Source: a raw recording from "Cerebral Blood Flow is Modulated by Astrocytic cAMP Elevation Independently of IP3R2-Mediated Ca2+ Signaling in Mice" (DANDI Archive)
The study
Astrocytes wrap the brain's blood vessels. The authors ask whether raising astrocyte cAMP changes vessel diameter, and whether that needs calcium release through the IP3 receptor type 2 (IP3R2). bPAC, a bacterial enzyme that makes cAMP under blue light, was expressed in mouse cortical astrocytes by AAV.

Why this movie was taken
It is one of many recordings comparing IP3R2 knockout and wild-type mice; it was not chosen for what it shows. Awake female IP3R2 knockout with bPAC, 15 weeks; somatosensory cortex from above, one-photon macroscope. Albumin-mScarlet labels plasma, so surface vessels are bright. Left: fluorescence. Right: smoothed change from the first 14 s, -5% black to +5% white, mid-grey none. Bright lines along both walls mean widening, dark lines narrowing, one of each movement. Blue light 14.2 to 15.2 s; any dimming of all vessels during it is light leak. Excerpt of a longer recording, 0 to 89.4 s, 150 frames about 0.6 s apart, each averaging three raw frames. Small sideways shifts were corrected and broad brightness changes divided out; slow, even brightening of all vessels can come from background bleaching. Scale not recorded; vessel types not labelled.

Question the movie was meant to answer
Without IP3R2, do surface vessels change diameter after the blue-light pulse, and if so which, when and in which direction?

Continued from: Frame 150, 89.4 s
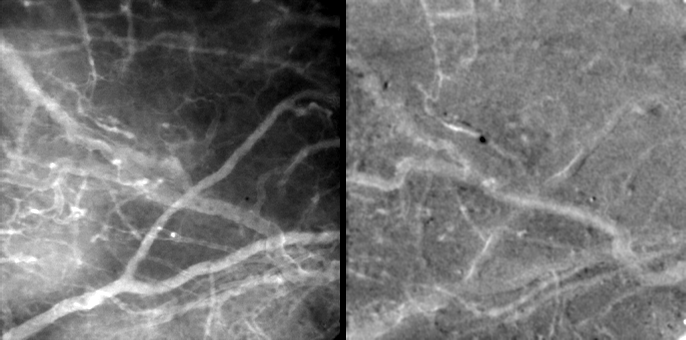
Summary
Arterial smooth muscle sets pial artery diameter, and astrocyte cAMP might relax it through routes that do not need IP3R2. In this awake knockout, the forked vessel, probably an artery, already widened by 2 to 5% near 1.8 s and narrowed slightly at 11.4 s, before the light. Just after the pulse it widened by about 11 to 15% along the whole visible tree, from 15.6 s to a peak at 16.8 s, lost this by 18.6 s and narrowed by 2 to 5% at about 19.2 to 20.4 s. Weak swings followed, including a widening at 31.2 s and a narrowing at 37.8 s. Two more large dilations, with a slim side branch, peaked at 44.4 s (about 10 to 14%) and 64.2 to 64.8 s (about 13 to 19%). Each collapsed within about 3 s, and the artery ended near baseline at 89.4 s. The probable venous trunk changed brightness across its lumen without clear wall movement, probably as its mix of plasma and red cells shifted. Flow in a small neighbouring vessel stayed intermittent throughout.

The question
Partly answered. The artery does change diameter after the light without IP3R2. It widens within about 1.5 s of light onset, peaks at 16.8 s at roughly three times the pre-light swings, and is back at rest by 18.6 s. A second recording of this mouse and one of two other knockouts also widen briefly at 15.6 to 16.8 s, so the light probably triggers this. Two wild-type recordings show no clear step then, but their arteries fluctuate too much for a comparison. The artery later dilates as strongly at 44.4 and 64.2 to 64.8 s without a flash. The veins show no clear diameter change, and no arterial change is sustained. The movie cannot say whether cAMP caused the first dilation: bPAC can act this fast in neurons but its signal there outlasts this response (half-time about 10 s) [PMC8522238], and startle or direct relaxation of muscle by blue light [PMC5290324] would also fit. Trials without bPAC, more wild-type trials and longer baselines are needed.

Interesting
1. The artery's three large dilations, one just after the light and two later, are alike in size and brevity, and each comes with a slight shift of the whole brain surface. They could share one cause, a startle or body movement relaxing the muscle or raising pressure, with the flash merely provoking the first. The widening is fairly certain, its cause is not. Recording whisking, locomotion, pupil and blood pressure, with flashes in mice lacking bPAC, would test this.

2. Red cells repeatedly gather at one junction beside the venous trunk, then drain and give way to plasma, before and after the light and without following arterial tone. This could reflect uneven partitioning of red cells between inlets, or brief stalls, perhaps from white cells. The dark columns' movement is clear, but their cell content is inferred. Fast two-photon imaging with labelled red and white cells would settle it.

3. The venous trunk's lumen brightens and fades over seconds, often with its tributaries. Its hematocrit may vary as tributaries contribute unequal blood, though focus or bleaching may add. I am moderately sure. Labelled red cells and line scans in each tributary would test it.

